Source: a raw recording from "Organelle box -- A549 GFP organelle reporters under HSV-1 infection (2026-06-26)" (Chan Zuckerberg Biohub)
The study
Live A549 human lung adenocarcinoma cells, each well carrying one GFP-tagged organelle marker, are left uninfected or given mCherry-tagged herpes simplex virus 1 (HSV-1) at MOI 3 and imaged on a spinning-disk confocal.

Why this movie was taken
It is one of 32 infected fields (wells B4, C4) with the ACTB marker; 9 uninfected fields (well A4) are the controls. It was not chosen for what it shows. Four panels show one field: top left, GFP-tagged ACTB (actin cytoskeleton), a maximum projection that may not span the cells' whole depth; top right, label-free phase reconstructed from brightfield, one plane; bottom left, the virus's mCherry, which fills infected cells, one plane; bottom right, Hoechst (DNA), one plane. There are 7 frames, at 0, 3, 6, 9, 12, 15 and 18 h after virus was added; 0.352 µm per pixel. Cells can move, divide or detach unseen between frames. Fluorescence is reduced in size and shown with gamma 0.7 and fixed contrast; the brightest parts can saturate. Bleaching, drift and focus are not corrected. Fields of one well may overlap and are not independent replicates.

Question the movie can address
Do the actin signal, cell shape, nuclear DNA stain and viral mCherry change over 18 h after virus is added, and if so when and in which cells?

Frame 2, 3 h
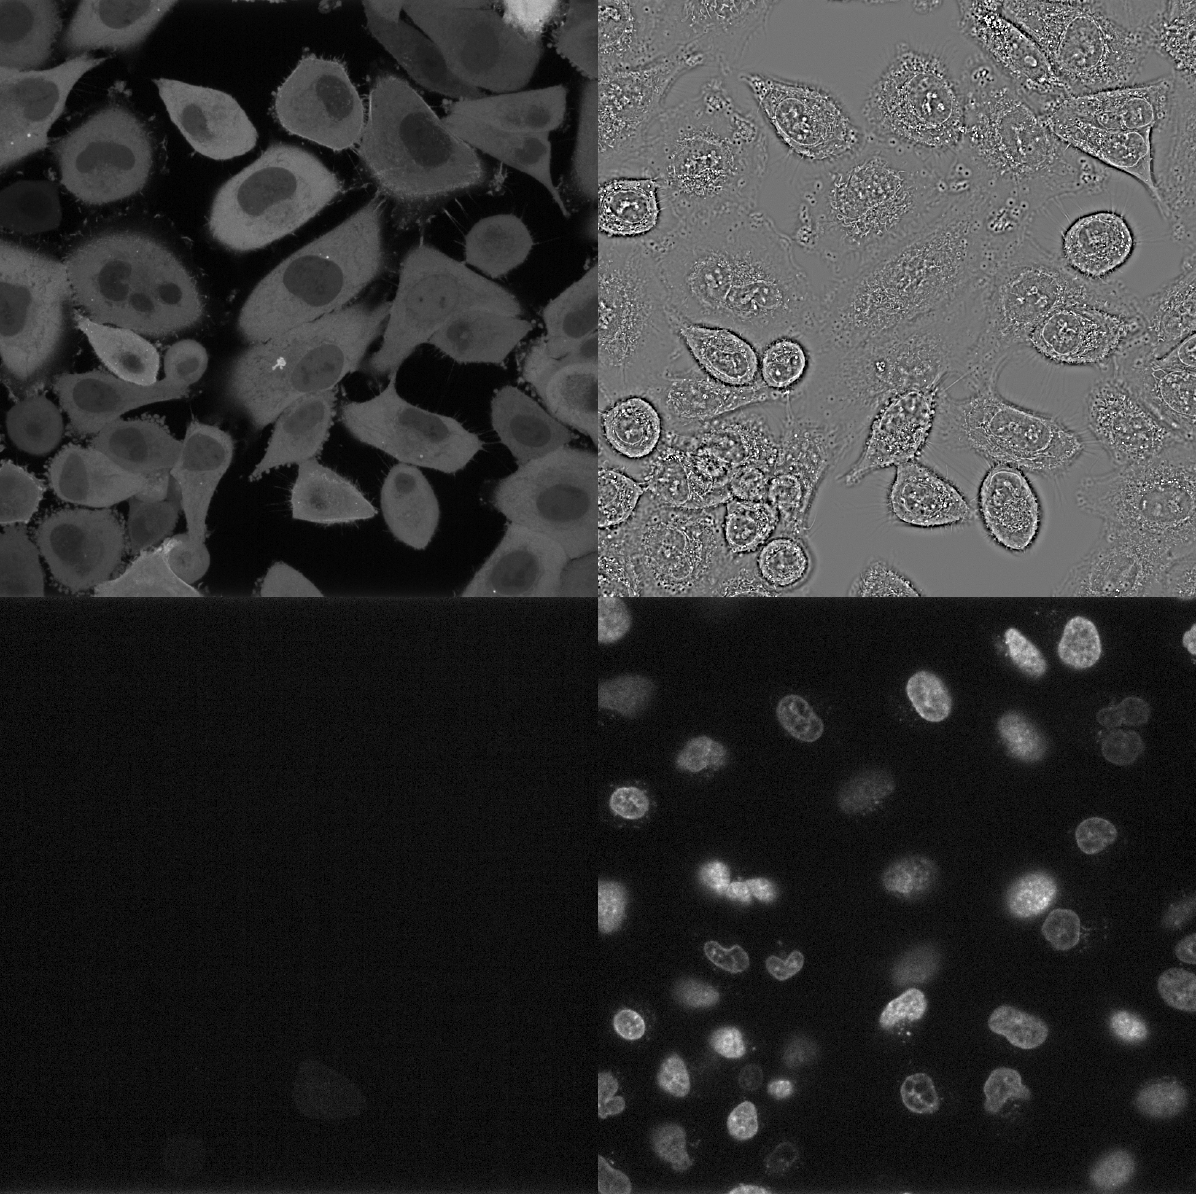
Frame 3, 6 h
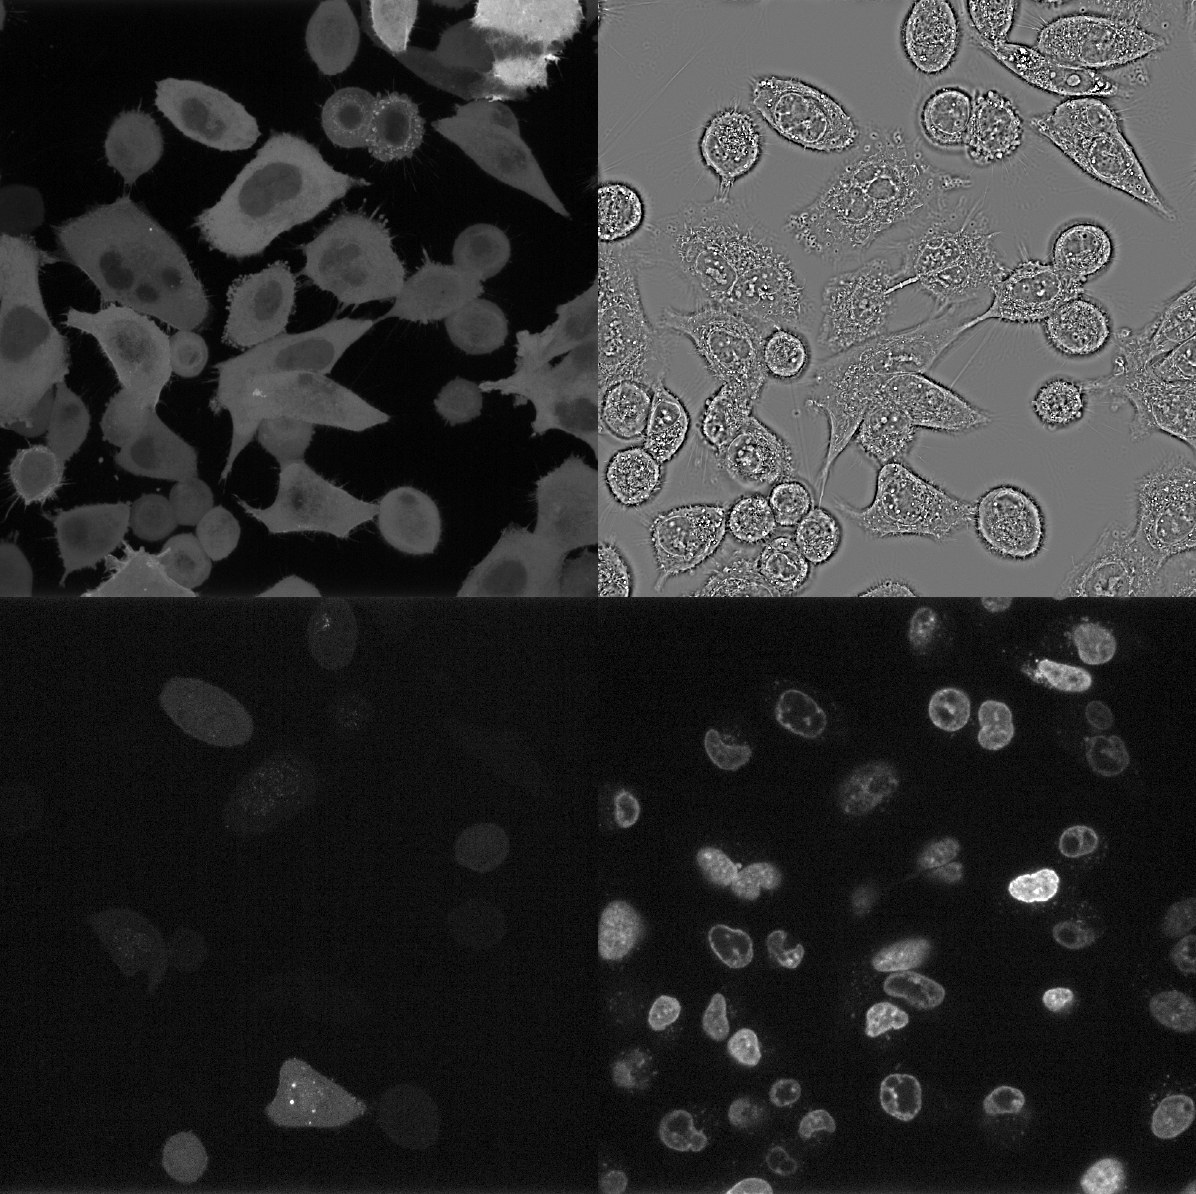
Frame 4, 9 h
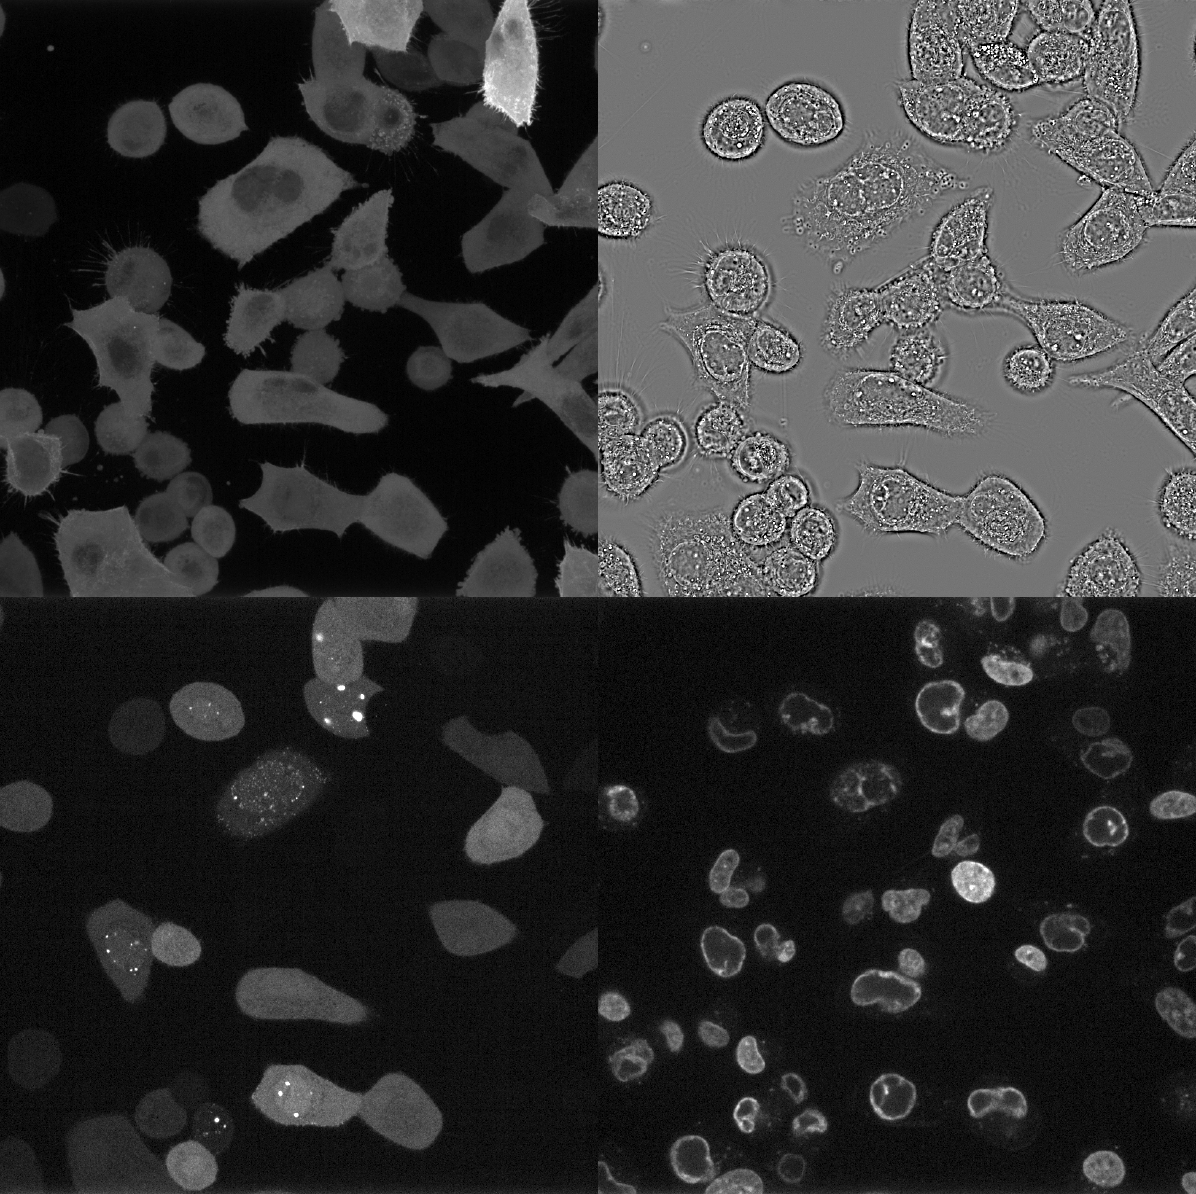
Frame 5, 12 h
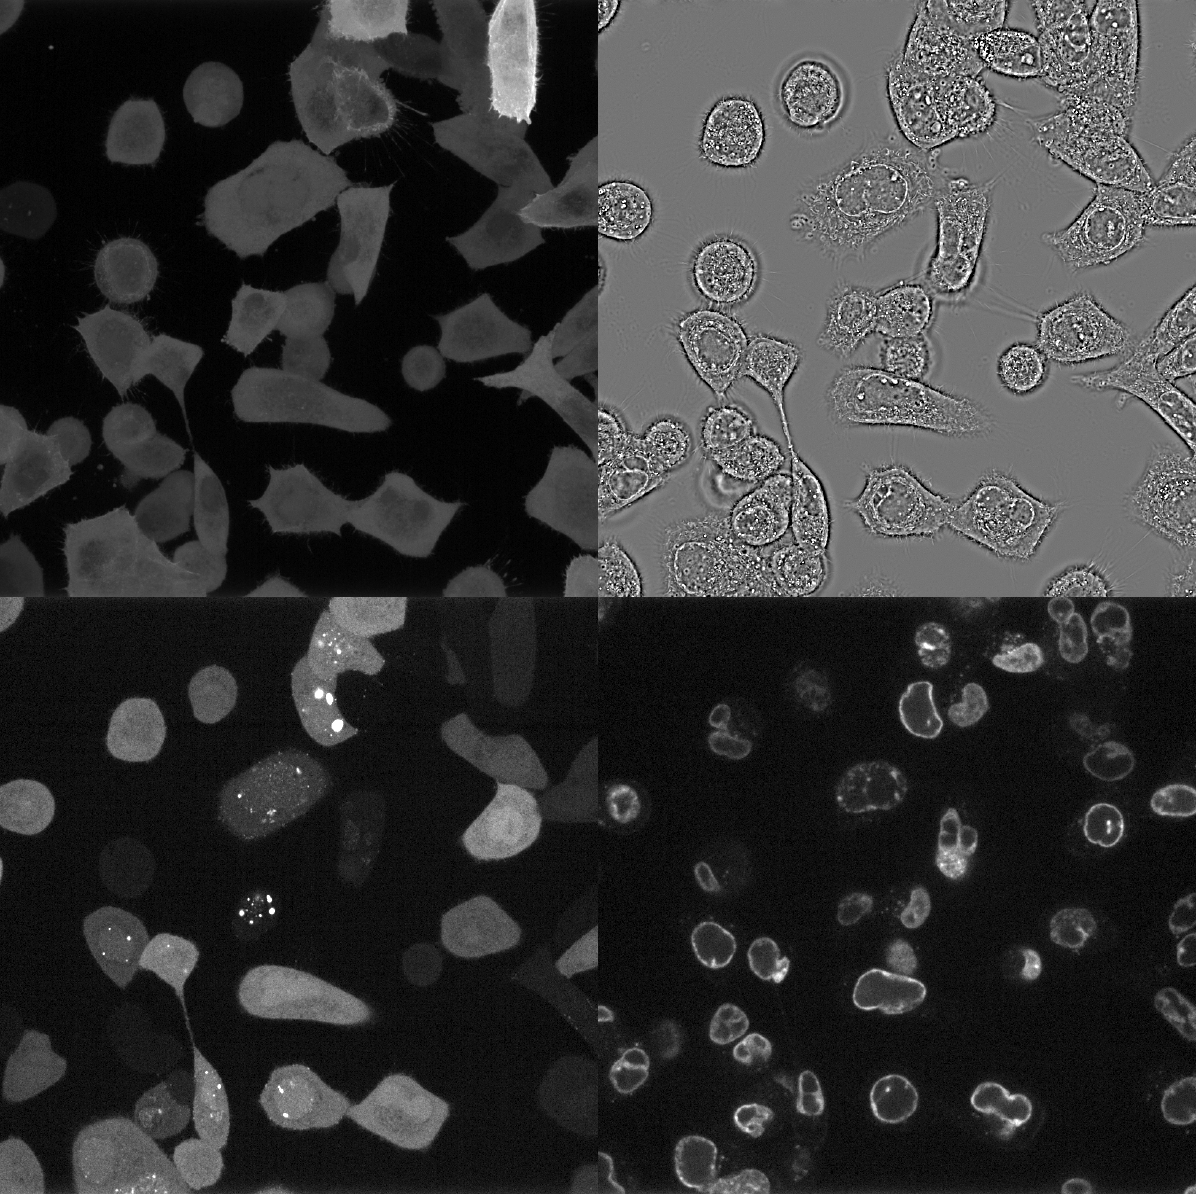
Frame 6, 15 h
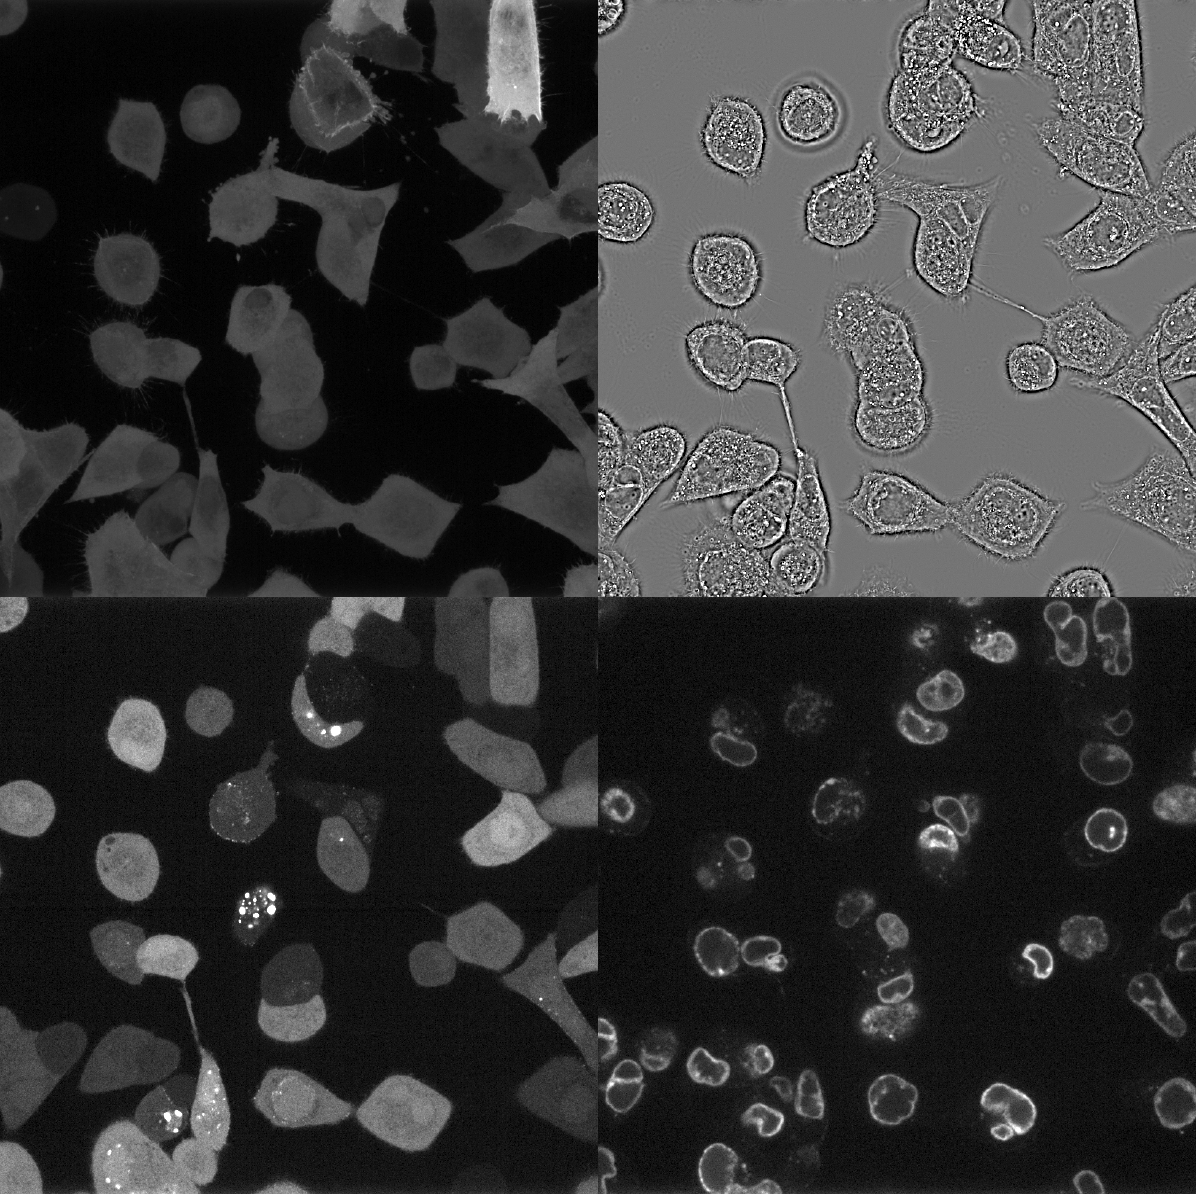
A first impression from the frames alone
Nuclei lose their GFP-ACTB exclusion, including in a cell that is still flat. Seen: nuclei are dark ovals in GFP-ACTB at 0-3 h and lose most of that contrast by 6-9 h. The earlier measurements put the nucleus-to-cytoplasm ratio at about 0.6 rising to 0.9, against about 0.55-0.6 in uninfected nuclei. In the broad cell, nuclear signal rises about 40% between 9 and 12 h while cytoplasmic signal falls and the footprint is unchanged. Known: cells normally export actin from nuclei. Inference: actin is entering or being retained in the nucleus during infection, or the nuclear barrier is leaking. Rounding in a maximum projection would mimic this in spheres, but explains the flat cell less well.

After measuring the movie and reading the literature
Tagged actin appears to enter some infected nuclei
In five hand-picked herpes-infected cells that were still spread out, the nucleus, which normally looks dark for tagged actin, reached about the cytoplasm's brightness between two frames three hours apart; most of the earlier, widespread fading of dark nuclei probably comes from cells rounding up.

Two decisive tests could not be run: GFP in a single plane, and an inert tracer too large for nuclear pores. What follows is what projections can show.

GFP-ACTB normally leaves nuclei as dark ovals. In this HSV-1 movie they fade, and the pixels point to two different things.

The first is widespread and mostly geometric. The median nucleus-to-cytoplasm ratio rises from 0.59 to 0.91 by 9 h, and similarly in three other infected fields, while two uninfected fields from one well stay at 0.49-0.60. The ratio follows small footprint at 6-15 h and is high in 78% of 37 mCherry-negative nuclei at 9 h. One cell rises from 0.62 to 0.86 on rounding and returns to 0.71 on re-spreading. Against this, mCherry-positive nuclei lead at 3 and 6 h, and the footprint relation is gone at 18 h. A projection of a sphere puts cytoplasm over its nucleus, so the fading of most nuclei is not evidence for actin entry.

The second is seen in five spread cells picked by eye (one here, three in B_4_6, one in C_4_8), so no rate is claimed. The broad cell holds 0.43-0.51 through 9 h, then reaches 0.96 at 12 h; its nucleus brightens 43% and its cytoplasm dims 24%. The radial method gives a smaller step, 0.64 to 0.99. The others reach 0.91-1.02 by mask, at 12 or 18 h; one began rising earlier and one final mask was split. Afterwards the centre is slightly brighter than the rim, which overlying cytoplasm should not produce. But the dip is 2-12%, and only 5% in the main cell. An automatic search found such dips in 29 of 335 late infected nucleus-frames and 0 of 155 uninfected, yet only about nine look clean, it missed the main cell, and just six of those uninfected nucleus-frames had a high enough ratio to compare. One infected neighbour stays dark at 18 h (0.71), with less mCherry than the switching cell beside it but more than the main cell when it switched.

I judge real entry in these five about 75% likely. A leaky nuclear barrier is the leading cause, untested; changed actin transport remains possible. mCherry does not discriminate.

The nearest paper opened (PMC6584977) reports dilated pores and an impaired envelope at 12-16 h in fixed HSV-1-infected cells and cites envelope breakdown. What is left as new is live, per-cell timing for actin. Papers on breakdown and on pore gating could not be opened, and the record has no paper.

The archive's raw 3D stacks could settle localisation directly.

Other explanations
Rounding or stack coverage in a maximum projection: favoured for the general rise; about 20% for the five spread cells. The projection may not span the cell depth, so a change in cell height or stack position remains possible, though the faint dark rim, nuclear gain and cytoplasmic loss argue against it.
Changed actin import/export or retention without a leak: about 30%. Ratios near 1 suit equilibration but do not exclude it.
Mitotic envelope breakdown: under 3%. Hoechst shows a marginalised rim, not condensed chromosomes.
Cell lysis or death: about 5%. The main cell rounds 3 h later, but B_4_6 c stays spread at 0.91 at 12 and 15 h.
Focus: about 5%. Phase contrast is steady (main 32.6 to 33.1 from 9 to 12 h) and drift is 0-3 px.
Bleaching: cannot raise a nuclear signal. Saturation: the cell lies far below the ceiling.
mCherry as a leak test: uninformative. It is already over the nucleus before the switch; the radial ratio changes little in four cells (1.30 to 1.30, 1.44 to 1.40, 1.26 to 1.36, 1.38 to 1.39) and rises in the main cell (1.14 to 1.36). It gives no support to a leak.
Free cleaved GFP: not excluded.

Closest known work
Nearest opened: PMC6584977, Wild 2019, HSV-1 in fixed Vero cells by electron microscopy and STED. Dilated nuclear pores and an impaired nuclear envelope at 12-16 h, fewer with the Us3 mutant; it cites Maric 2014 for HSV-1 envelope breakdown. Same: late loss of the nuclear barrier. Differs: fixed cells, capsids rather than a host protein, no single-cell timing. Left as new: only the per-cell timing of GFP-actin in five live cells.
PMC4101023 (Maric 2014, envelope breakdown and viral fusion proteins): tried, not in the open collection; known here only by title and citation.
PMC2519620 (Hofemeister and O'Hare 2008, nuclear pore composition and gating in HSV-infected cells): tried, not in the collection. Its title is directly relevant and it could support or oppose the leak reading.
PMC8745530 (opened): review of nuclear actin and lamins in viral infection; nuclear F-actin filaments in alphaherpesvirus-infected neurons, disputed in fibroblasts. Here the signal is diffuse, not filamentous.
PMC8146395 (opened): egress review naming envelope breakdown and defective pores as alternative routes.
PMC5378911 (opened): channels through marginalised chromatin; no barrier leakage found in the passages read.
PMC4999551 (not opened; abstract only): nuclear F-actin in cytomegalovirus infection.

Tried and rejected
Population ratio as evidence of infection-driven entry: rejected, because it follows footprint, appears in mCherry-negative nuclei and reverses in one re-spreading cell; the 3 and 6 h mCherry comparison goes the other way.
Restricting automatically to spread cells (footprint over three times nuclear area): leaves 0-3 per infected field from 12 h, so no rate could be given.
Automatic rim-dip count: weak support only. Many of its 29 hits are overlaps, small nuclei or round cells, it missed the main flat cell, and few uninfected nuclei have a high ratio to compare.
mCherry ratio as a leak test: hand masks fell on thin edges in one plane (2.2 to 5.3), radial profiles show 1.1-1.4; not used.
Projected sum as a mass budget: not used, because thickness is unknown and the 12 h mask is not clean.
Single-plane GFP, an inert tracer and inhibitors: not available in these movies.

